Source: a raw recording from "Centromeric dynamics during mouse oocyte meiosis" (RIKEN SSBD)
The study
Confocal time-lapses of mouse oocytes, covering SUMO, PIAS ligases, Sgo2 and PP2A at centromeres, and centromeric cohesion. This is one raw recording of many, not chosen for what it shows, and it may be uneventful.

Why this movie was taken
The oocyte expresses mEGFP-Rec8f(nc)-mCherry-CENP-C, two tags at kinetochores joined by a Rec8 fragment that is, by its name, non-cleavable ("mut" in the file name). Sister files carry a cleavable fragment, so this is presumably the control in a test of Rec8 cleavage; that purpose is inferred. Left: fluorescence, mEGFP green and mCherry magenta, probably both on the fusion (the archive's colour key seems copied from another set); overlap looks white. It is a maximum projection of only 5 planes 3.9 µm apart, so depth is lost and objects between planes may be missed. Right: transmitted light, middle plane. Field 35 µm, 0.138 µm per pixel; 270 frames about 2.01 min apart, 0 to 539.9 min, no printed clock. Starting stage not recorded. Whole-field jumps are probably re-centring. Smoothed, gamma 0.8, fixed contrast per channel; bleaching uncorrected.
Question the movie was meant to answer (inferred): how do the positions and relative intensities of the two tags behave over time in this oocyte?

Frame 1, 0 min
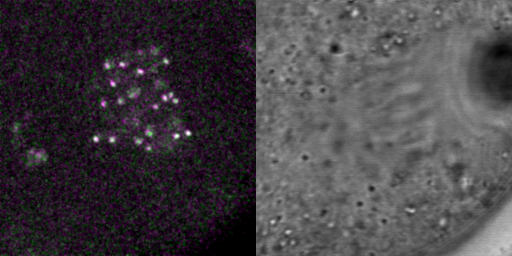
This is part of a mouse oocyte, probably in meiosis I, with its chromosomes gathered near the cortex. Normally, 20 bivalents each carry two pairs of fused sister kinetochores, which spindle microtubules pull toward opposite poles. At anaphase I, separase cuts Rec8 cohesin on the chromosome arms so that homologs part, while Sgo2-PP2A protects pericentromeric Rec8 and holds sisters together until meiosis II. In other work, a smaller pool of Rec8 at the centromere itself is also cut at anaphase I, which lets sister kinetochores act separately in meiosis II (PMC8629431).

The fusion anchors a Rec8 fragment at kinetochores through CENP-C. If the fragment were cleaved, mEGFP should drift away and leave mCherry behind. This version, presumably uncleavable, should keep both tags together even when separase acts, and so control for bleaching or dimming.

Now roughly 25 to 30 discrete kinetochore spots carry both tags, spread over roughly 13 µm. That is fewer than the 40 sister pairs expected, as sparse planes would explain. In transmitted light, parallel streaks in a granule-poor zone overlap the spots, probably stretched bivalents or spindle fibres, which suggests late prometaphase or metaphase I; one frame cannot settle this. Fainter, diffuse patches also hold both tags: a cluster about 15 µm from the centre of the set and a weaker patch about 18 µm away on the opposite side. Lying nearly in line through the kinetochores, they probably mark the two spindle poles. The large dark sphere is probably an injection oil droplet.

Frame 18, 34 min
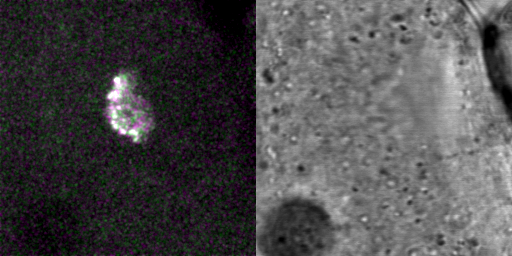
The oocyte has gone through anaphase I, so it was near the end of metaphase I when filming began. Kinetochores still form one field at 6 min, a gap opens through it at 8 to 10 min, and two sets stand about 16 µm apart at 12 min and about 25 µm apart at 16 min. Separase has presumably cut the native arm Rec8, freeing homologs to be pulled apart. The sets part along the line through the faint outlying patches, supporting my guess that these marked spindle poles.

One set then leaves the field, probably into a first polar body: the cortex indents at 16 min, and a granule-free zone, probably spindle midzone, lies between the remaining set and the cell edge. That remaining set, presumably the oocyte's own, packs from roughly 14 to 10 µm long by 34 min.

Its summed signal in both tags roughly triples between 12 and 34 min, until half the chromosomes outshine the whole metaphase field. Crowding alone does not easily explain that. Chromosomes may be gathering into a sampled plane, or kinetochores may be taking up more fusion.

The ratio of mEGFP to mCherry on kinetochores does not fall (about 0.95 before anaphase, 0.94 from 8 to 34 min). In a sister movie with the cleavable fragment, the same ratio drops to about half within minutes of anaphase I, so the linker here has resisted separase.

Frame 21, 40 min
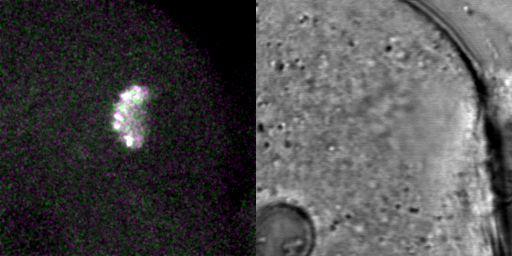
The oocyte's retained chromosomes are in late anaphase or telophase I and still drawing together. The kinetochore set shortens only slightly, from about 10 to 9 µm, and narrows from roughly 6 to 5 µm, so compaction has slowed. The hollow outline at 34 min closes into a crescent that bulges away from the cell edge. This may be a ring of kinetochores around the spindle axis turning edge-on, so some of the narrowing could be tilt.

The granule-free zone persists between the set and the cell edge, and by 40 min it reaches almost to the edge. The granular strip there has thinned, probably as the midzone narrows and cytokinesis proceeds, although the focal plane also shifts. Neither polar body nor closed furrow can be confirmed.

Both tags stay together on the crowded kinetochores, with no evident loss of mEGFP relative to mCherry. Probably the linker remains uncut, but overlap in this packed mass is a weak test.

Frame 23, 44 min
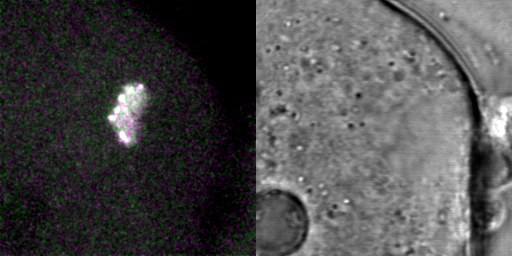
The oocyte's retained chromosomes have almost stopped compacting, which fits telophase I. Their kinetochore set stays roughly 8.5 to 9 µm long and about 5 µm wide, still bowed away from the cell edge. Bright spots along the bowed side look more distinct at 44 min, but a small tilt or focus shift could explain that.

The cortex facing the chromosomes changes more. It straightens along the granule-free zone, leaving a sharp bend above, and lies perhaps 1 µm closer to the kinetochores. Rounded, membrane-like outlines come into view just outside. At 44 min, diffuse fusion protein fills a second body beyond a dark gap there, about as strongly as it fills the oocyte's own cytoplasm. A membrane outline alone could be an old fold, but cytoplasm carrying the fusion has to come from this oocyte, so this is probably the first polar body being pinched off as the actomyosin furrow closes around the midzone. Its kinetochores are not in view, and a focus shift may have exposed a boundary that was already there.

Both tags remain together on the kinetochores, with no clear relative loss of mEGFP, still consistent with an uncut linker.

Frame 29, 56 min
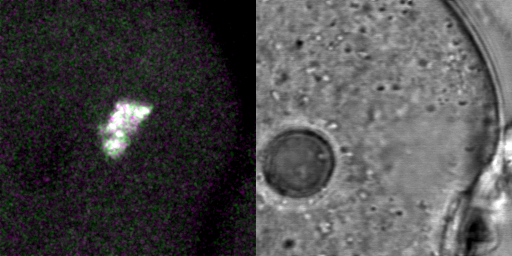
The oocyte remains in telophase I and turns as it finishes: the kinetochore set tilts by about 20°, and the oil droplet swings around it by a similar angle. The droplet also comes from about 21 to 12 µm away, so cytoplasm probably shifts too, through flow, division forces or rotation out of plane.

The cortex bends into a notch roughly opposite the middle of the kinetochore set, along the inferred spindle axis. The granule-free zone reaches this notch, and faint streaks near it at 52–54 min may be midzone microtubules. This fits the actomyosin furrow pinching around the midzone, although turning could also bring an existing fold into focus. Beyond the notch, a second body keeps diffuse fusion fluorescence close to that of the oocyte's cytoplasm, separated from it by a dark gap throughout. It is probably the first polar body, although its kinetochores stay out of view.

The kinetochores remain packed within about 8–9 µm, so compaction has largely ended, yet their summed signal is still slightly higher than at 44 min in both tags. Their outline becomes a wedge with a protruding corner, which could be a changed viewing angle. Both tags stay together, with no clear relative loss of mEGFP.

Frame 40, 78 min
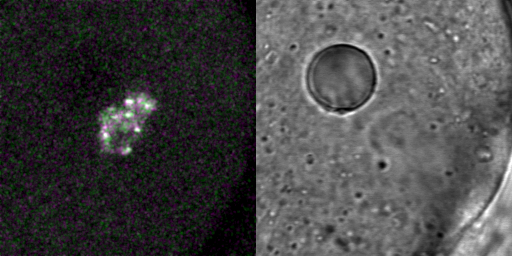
The oocyte's chromosomes loosen from their telophase I pack, probably as it enters prometaphase II; mouse oocytes normally pass between the meiotic divisions without building a nucleus. Kinetochores are still crowded at 60 min, but separate spots emerge from about 70 min. By 78 min they loosely ring a dimmer centre, and the set has widened from roughly 5 to 6.5 µm while lengthening only from about 9 to 10 µm. Spindle remodelling could release and rearrange the chromosomes this way, although tilt could also open a ring to view.

The granule-free zone becomes less distinct as granules appear in it, fitting midzone breakdown or a focus shift. The cortical notch smooths away and the probable polar body leaves the view, so cytokinesis may have finished or the fold may have left the plane. The oil droplet swings about 70° around the kinetochores while their long axis turns only about 10°, which argues against simple in-plane turning here.

Both tags dim together, losing roughly a third of their summed signal. Bleaching is an unlikely cause, because the signal rose until 56 min under the same imaging. Unpacking and depth probably contribute, and some fusion may leave the kinetochores. With no selective mEGFP loss on the better-resolved spots, the linker still looks uncut.

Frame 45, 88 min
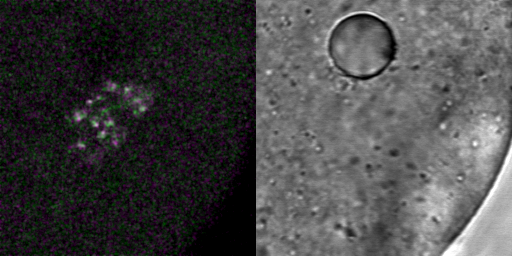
The oocyte's chromosomes are now really scattering, which strengthens the case for prometaphase II. Their kinetochores stay compact until about 82 min, as a hollow, rounded group with a smaller lobe beside it, then spread quickly from 84 min. By 88 min the set has grown from roughly 10 by 6.5 µm to about 13 by 8 µm. Tilt could open up one axis, but growth along both, with wider gaps between spots, favours real separation. Probably a new meiosis II spindle is assembling among the chromosomes, with microtubules and motors pushing and pulling them apart before alignment. No spindle or metaphase plate is visible yet.

The nearby cortex is smooth and convex, and granules now occupy the former midzone region. Rolling of the oocyte could explain much of this, so cytokinesis cannot be judged here.

Both tags lose more than half of their remaining kinetochore signal in these ten minutes, while the cytoplasm around them does not dim to match. That is too fast and too local for bleaching. Spreading between planes accounts for some of it, and kinetochores may also shed fusion as the cell returns to M phase. The loss is equal in mEGFP and mCherry, so it is not cleavage, which would spare mCherry. These dispersed spots test the linker better than the packed mass did, and it still appears intact.

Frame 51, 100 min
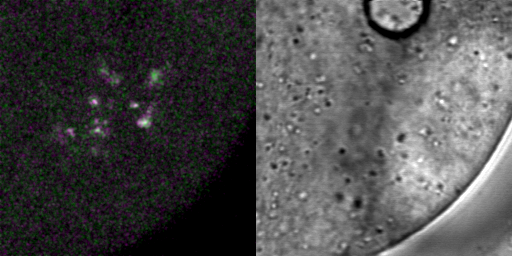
The oocyte's chromosomes keep moving apart, most likely in prometaphase II, and their kinetochores now form two irregular groups. The smaller lobe noted earlier becomes a separate group by 90–92 min, leaving a gap nearly empty of kinetochores. The groups' centres drift only slightly farther apart, from about 6 to 7 µm, while the whole set reaches roughly 14 by 11 µm. This slow change, with stragglers and uneven group sizes, does not look like anaphase. Chromosomes may be arranged around a growing spindle, pushed outward by microtubules before kinetochores attach and align, so the gap could be the spindle's interior. Neither spindle nor metaphase plate can be seen.

Fewer spots are visible at 100 min, probably because chromosomes now sit between the sparse planes; the droplet's changing focus shows that depth is shifting.

Individual kinetochores briefly favour one tag or the other, but both tags persist in both groups. With no sustained mEGFP loss, the linker still appears uncut.

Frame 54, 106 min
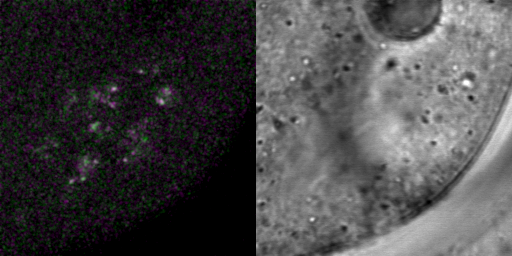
The oocyte's chromosomes remain unaligned, most likely in prometaphase II. Their kinetochores now lie in scattered clusters over about 18 by 15 µm, including faint patches at the edge. Many sharp spots reappear by 102–104 min, so the sparse view at 100 min largely reflected depth rather than loss. Some of the wider spread may likewise be rotation, since the droplet and granules change focus too.

Several clusters surround a central gap, so the two groups described earlier may be parts of a loose ring. Smooth, granule-poor cytoplasm partly overlaps this gap, giving weak support to a forming spindle there, although fibres cannot be seen and the droplet may affect the shading. Some small spots at 104 min sit about 1 µm apart, possibly sister kinetochores becoming distinct, but neighbouring chromosomes would look the same.

Both tags persist. Individual spots favour one or the other at 104 min, but by 106 min both are dim and mixed again, so this does not show linker cleavage.

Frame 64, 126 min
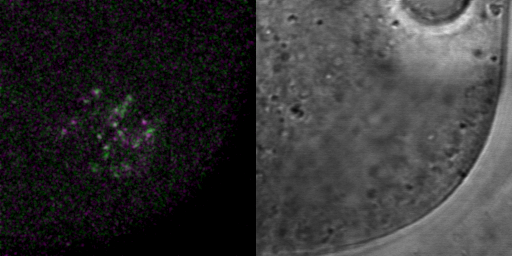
The oocyte's chromosomes stop scattering and begin to regather, probably the start of congression in prometaphase II. Their kinetochores ring a fairly empty centre at 110–112 min, with outliers deeper in the cytoplasm, and span about 19 µm until 116 min. By 120 min many crowd together while others trail in a line, and by 126 min the span is about 13 by 12 µm, with few outliers. Microtubule attachments and motors are probably drawing chromosomes inward, although rotation or loss of outliers between planes could contribute. No metaphase plate has formed.

Much of the bright, smooth patch noted at 106 min moves with the droplet, so it was probably optical and weak evidence for a spindle. A separate granule-poor area overlaps the kinetochores at 116 and 126 min, better fitting a spindle that excludes organelles, but granules appear there at 120 min.

Both tags persist on the sharper spots. The balance alternates between frames, and mEGFP is prominent at 126 min, so the linker still appears uncut.

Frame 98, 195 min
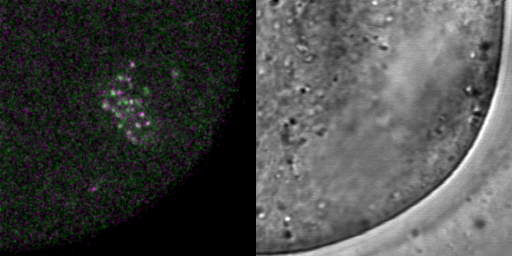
The oocyte's chromosomes are gradually congressing in prometaphase II. Their kinetochores tighten from about 13 by 12 µm to a compact band roughly 10 by 5 µm, with no lasting dispersal, probably as microtubule attachments and motors balance pulls from both poles. The path is uneven: a band at about 149 min opens into two groups at 161–173 min, then becomes one set again by 183 min. Anaphase would not reverse like this, so the gap more likely shows a loose ring or curved plate from another angle. The band may be an early metaphase II plate, but tilt could also narrow it.

The kinetochores lie along the deep edge of a granule-poor zone facing the cortex, consistent with a spindle excluding organelles. Two faint signals lie about 8 and 12 µm from the band's centre. One is roughly perpendicular to the band and could be pole-associated fusion, or both could be unaligned chromosomes.

Both tags remain on the now sharper spots without sustained mEGFP loss, as an uncut linker predicts.

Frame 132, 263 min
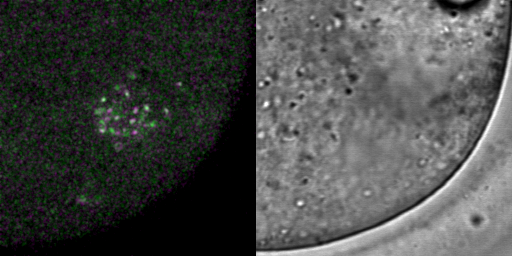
The oocyte holds its chromosomes together without segregating them, consistent with late prometaphase or metaphase II, where mouse eggs normally arrest until fertilisation. Their kinetochores open into two arms at 207 min, regather into a band about 10 by 5 µm at 229 min, then form a rounder, partly hollow group roughly 9 by 8 µm from 241 min. No stable plate is established.

The two faint outlying signals recur on opposite sides of the kinetochores, about 20 µm apart, and at 229 min the band lies nearly across the line joining them. This strengthens the idea that they mark spindle poles, as in meiosis I, though unaligned chromosomes remain possible. If they are poles, their unchanged separation at 263 min means tilt alone poorly explains the rounding, so chromosomes may have loosened along the spindle.

Individual spots favour either tag, but mEGFP remains prominent at 263 min, with no sustained loss suggesting linker cleavage.

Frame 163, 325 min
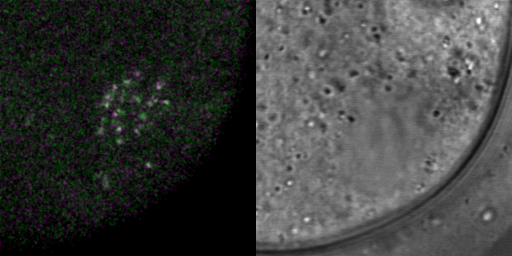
The oocyte still holds its chromosomes without segregating them, as expected in late prometaphase or metaphase II. For about an hour its kinetochores keep a loose, rounded arrangement, roughly 8 to 10 µm across, and neither flatten into a plate nor part into two sets. Mature mouse eggs normally wait here because Emi2 restrains the APC/C and keeps separase inactive. The rounded shape could be unaligned chromosomes or a plate seen partly face-on.

A spindle is better supported now. The granule-poor zone on the cortical side of the kinetochores, and partly overlapping them, grows more distinct, and faint streaks cross it at 315–325 min, probably microtubule bundles. The outlying signals are of two kinds. A broad, diffuse patch persists about 11–14 µm away and still fits a pole with fusion gathered on it. A sharper spot on the cortical side appears about 7 µm from the centre at 265 min, moves out to about 11 µm by 303–309 min and lies 9–10 µm away by 325 min. Being compact and mobile, it may be a stray chromosome, or a small microtubule-organising centre.

Both tags keep about the same brightness on the kinetochores as at 263 min. With separase presumably inactive, this stability says little about cleavage resistance.

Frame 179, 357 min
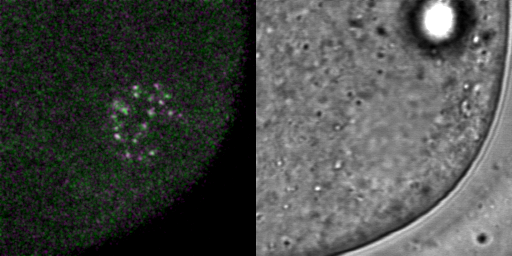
The oocyte still keeps its chromosomes together, consistent with a maintained metaphase II-like arrest, but its spindle is probably tipping in depth. The kinetochores stretch from about 9 to 12 µm long at 347 min, then return to roughly 10 by 10 µm, without forming two separating sets. By 357 min many form a loop around a nearly empty centre, with a few trailing toward the cortex.

The diffuse patch on one side closes from about 11 µm to 7–8 µm from the kinetochores' centre by 351–355 min, then is no longer separate. The sharper spot on the cortical side closes too, from about 10 to 7 µm, and joins the edge of the loop. If the patch marks a pole, tipping the spindle toward an end-on view would explain both approaches and the loop together. A stray chromosome congressing would explain the sharper spot alone.

The granule-poor zone, probably spindle, is clear from 335 to 351 min, then becomes indistinct as the droplet enters view and focus shifts, so spindle loss is unlikely. Both tags persist, their balance alternating without lasting mEGFP loss.

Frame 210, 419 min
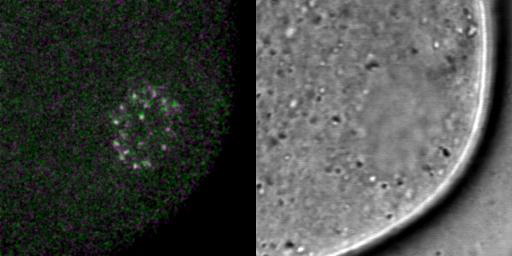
The oocyte keeps its sister chromatids together through another hour, consistent with metaphase II arrest, and its spindle is probably seen nearly end-on. The kinetochores settle into a lasting oval loop about 9–10 by 10–12 µm across, with a few spots inside. A metaphase plate seen face-on would look like this, and would explain why no steady outlying pole signals flank it now. A loose, unaligned ring remains possible, because the sparse planes cannot show its thickness.

The granule-poor zone now broadly coincides with the loop and extends toward the cortex, as expected of a spindle excluding organelles. At 399 min it contains about thirty short, evenly spaced dark bodies about 1 µm wide, with paler worm-like forms at 389 and 409 min; their contrast follows focus. They could be chromosomes or bundles of spindle microtubules cut across, and nothing here separates the two.

Both tags persist on the kinetochores, though individual spots alternate in balance. With no anaphase, this continues to test stability rather than resistance to separase.

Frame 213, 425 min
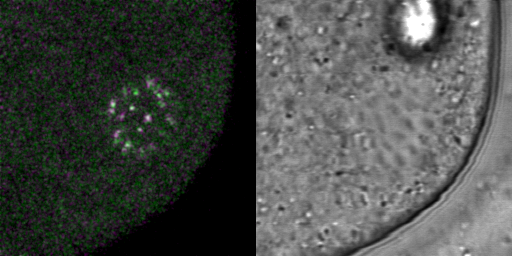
The oocyte still shows no sister separation, consistent with metaphase II arrest. Its kinetochores keep a loop about 9 by 11 µm across, with several spots inside by 423–425 min. A few more interior spots, with no second set forming, fit a nearly face-on plate shifting slightly in depth; the droplet's return and the changing cell-edge contrast show that focus moved too.

The spindle region again shows fine structure without a label. At 425 min, about thirty short bodies, roughly 1–1.5 µm long and often similarly slanted, fill the granule-poor zone. They appear pale at 421–423 min and dark at 425 min, so the reversal is optical. They outnumber the 20 chromosomes expected, and a good share lie beyond the kinetochore loop toward the cortex, so not all can be whole chromosomes of a plate. Chromosome arms seen separately or microtubule bundles cut obliquely would both fit, and the bodies cannot be matched one-to-one with kinetochores.

Both tags persist, including on a bright interior spot at 425 min. A patch strong in mCherry near the cortex appears only at 423 min, so it says nothing about cleavage.

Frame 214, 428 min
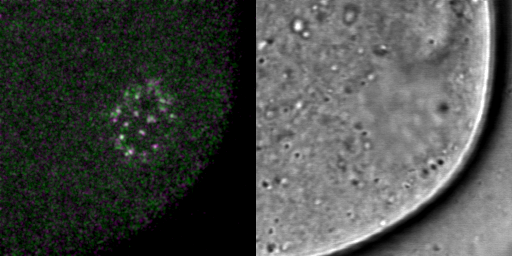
The oocyte still keeps its sister chromatids together, and its kinetochores barely move in these two minutes, as expected in metaphase II arrest. They keep a loop about 9 by 11 µm across, and four or five interior spots hold a similar arrangement with shifts of less than about 1 µm. That persistence suggests chromosomes held in place by balanced spindle pulls, fitting a nearly face-on plate, although sparse planes still hide its thickness.

The spindle region also persists: smooth, granule-poor cytoplasm overlaps much of the loop and reaches toward the cortex. The distinct short bodies seen at 425 min are now vague pale patches, while the cell edge reverses contrast and the droplet blurs. This is a focus change, so it shows neither chromosome decondensation nor spindle loss, and it does not help decide whether those bodies are chromosomes.

Both tags remain on the loop and interior kinetochores. One spot at the loop's edge favours mCherry, but without a sustained trend this does not indicate linker cleavage.

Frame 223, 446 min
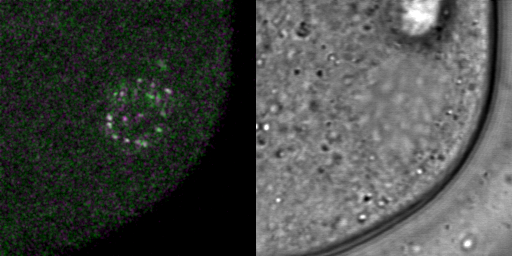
The oocyte still keeps its sister chromatids together, consistent with metaphase II arrest, while its chromosomes or spindle probably tip slightly. The kinetochore loop stretches at one end to about 13 µm by 438–440 min, then is rounder again at 446 min, roughly 9 by 9 µm, with one faint patch left about 7 µm from its centre. A set that extends and regathers without splitting is not anaphase; tipping could bring a deeper end into the sampled planes. The patch may be a pole carrying some fusion or a chromosome just out of focus.

The granule-poor spindle region persists and again holds short, pale bodies. Some lie cortical to the loop, so chromosome arms could explain them, but microtubule bundles remain possible. The rippled cell edge at 440 min is probably movement during scanning, not cortical contraction.

Both tags persist on the kinetochores. The patch favours mEGFP and some spots mCherry, without a sustained shift suggesting linker cleavage.

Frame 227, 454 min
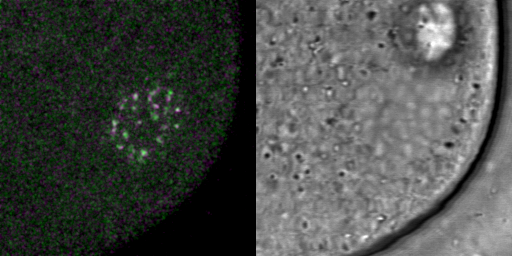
The oocyte keeps its sister chromatids together for another eight minutes, consistent with metaphase II arrest. Its kinetochore loop stays about 9 to 10 µm across with several spots inside, and its roughly 1 µm shift follows the cell edge, so it is mostly drift of the whole cell. The steady size and open centre still fit a nearly face-on plate. The faint patch seen beside the loop at 446 and 448 min is no longer separate from 450 min. It may have joined the loop or slipped between planes, so it remains unidentified.

The granule-poor spindle region still overlaps the loop and extends toward the cortex. Its pale bodies look rounder and more evenly spaced at 452–454 min. Chromosomes would look this way, but so would microtubule bundles seen end-on, and the focus is shifting.

Both tags persist on the kinetochores. Many spots favour mEGFP at 452 min and several favour mCherry at 454 min, so there is no sustained mEGFP loss.

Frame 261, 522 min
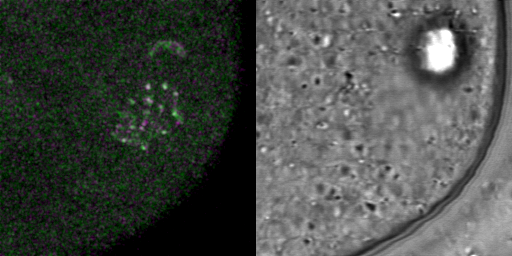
The oocyte still keeps its sister chromatids together, and its metaphase II spindle has probably tipped enough to bring one pole into view. The kinetochores stay one set, going from about 9 by 10 to 9 by 9 µm. Short, faint fragments recur about 8–9 µm from the set's centre from about 476 min, and strands appear there at 488 min. By 500 min these give way to a separate smooth arc about 5 µm wide, which lies 9–10 µm from the centre by 522 min and is concave toward it. Mouse eggs lack centrioles, and their microtubule-organising centres, which merge to form the two poles (PMC4501430), often make C-shaped caps, so this strengthens the idea that some fusion gathers there. The arc borders the oil droplet in projection, but it is not fixed to it: its distance from the droplet's centre falls from about 4 to 2.5 µm between 506 and 522 min. Signal on the droplet is therefore less likely, though no opposite pole is clear.

The arc lacks discrete kinetochore spots, so it is unlikely to be a set separating in anaphase II. The granule-poor spindle region persists, its pale bodies blurring with focus. Both tags remain on kinetochores and arc, without sustained mEGFP loss.

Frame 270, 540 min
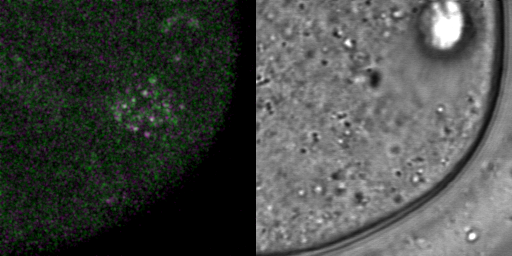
The oocyte ends the recording with its sister chromatids still together, consistent with metaphase II arrest, and its spindle has probably tipped farther toward a side view. The kinetochores stay one set but flatten along the direction of the arc, from about 9 to 6 µm at 538 min, reopening to about 8 µm at 540 min. Meanwhile the arc moves out from about 10 to 12–13 µm. Narrowing of the plate as a pole moves away is what tipping predicts.

A faint patch about 12–13 µm away on the opposite side is plainest at 540 min, and signal also shows weakly there when the preceding 16 minutes are averaged on the kinetochores. It lies almost exactly in line with the arc through the set, which sits between the two as a plate would. It is therefore probably the second pole, making the spindle about 25 µm long, although the patch is weak. Two caps on opposite sides also make signal on the droplet an unlikely source of the arc, even though the droplet moves out with it. A faint spot recurs between arc and kinetochores, perhaps a stray chromosome.

Smooth cytoplasm spans much of that gap, as a spindle would produce. Both tags persist on kinetochores: the linker shows no sustained mEGFP loss, but only anaphase I tested it against separase.

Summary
In meiosis I, separase cuts Rec8 on chromosome arms so that homologs part, while Sgo2-PP2A protects pericentromeric Rec8 and holds sisters together for meiosis II; a centromeric pool is also cut, letting sister kinetochores act separately (PMC8629431). This oocyte starts near the end of metaphase I. Its kinetochores are one field at 6 min, split from 8–10 min and form two sets by 12 min. One set leaves, probably into a polar body: from 44 min a second body with fusion-bearing cytoplasm lies beyond a dark gap, though its chromosomes are never seen. The retained set packs together and brightens to about 56 min, then loosens by 78 min. From 84 min the chromosomes scatter, spanning about 19 µm by 110–116 min, most likely in prometaphase II as a new spindle assembles. They regather from 120 min into a band about 10 by 5 µm at 195 min. From 241 min they form a rounder set, often a loop, with no sister separation through 540 min. This fits metaphase II arrest, when Emi2 normally restrains the APC/C. The plate is probably seen from changing angles, nearly end-on around 360–450 min and closer to side-on at the end.

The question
Within its sampling limits, the movie answers this clearly for anaphase I. The ratio of mEGFP to mCherry on kinetochores is about 0.95 before anaphase and 0.94 from 8 to 34 min, when separase should be active. In a sister movie with the cleavable fragment it falls from about 1.05 to 0.5 within minutes of anaphase I and takes over an hour to recover. Replacement of cut protein is therefore too slow to have hidden full cleavage here; a small cut fraction could still be missed. Afterwards the ratio drifts up to about 1.1, the opposite of cleavage, and cytoplasmic mEGFP also gains on mCherry, so different bleaching or maturation of the tags is likely. Both tags fall together about threefold between 60 and 90 min, then stay nearly steady for over seven hours, so bleaching cannot explain that fall. Individual spots alternate in balance between frames without a lasting trend. Meiosis II adds stability evidence only, because no anaphase II occurred. Several oocytes of each kind, imaged in dense stacks, are still needed.

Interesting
1. Fusion protein may gather at spindle poles. Faint patches lie on both sides along the anaphase I axis, and from 500 min an arc faces the kinetochores, with a weak patch opposite it near the end, about 25 µm away and in line through the set. CENP-C or overexpressed fusion may associate with microtubule-organising centres. Confidence is moderate; stray chromosomes could explain the sharper spots, and the arc shifts relative to the droplet. Co-imaging pericentrin, with CENP-C lacking the Rec8 fragment as a control, would test this.

2. Kinetochore signal swells between the divisions. The retained half outshines the whole metaphase field by 34 min, peaks near 56 min and falls by 90 min, equally in both tags. Fusion could load while Cdk1 activity is low and leave as M phase resumes, or packing and depth could exaggerate it. The change is certain, its cause is not. Dense stacks with summed intensities per kinetochore would decide.

3. Chromosomes scatter widely before congressing (84–126 min). This could reflect microtubules pushing chromosomes outward before stable attachment. Scattering is fairly certain, but its cause is not, and rotation adds to it. DNA and tubulin labels, in injected and uninjected oocytes, would show whether the fusion exaggerates it. A DNA dye would also show whether the roughly thirty short bodies in the granule-poor zone (clear at 399 and 425 min) are chromosomes or microtubule bundles.

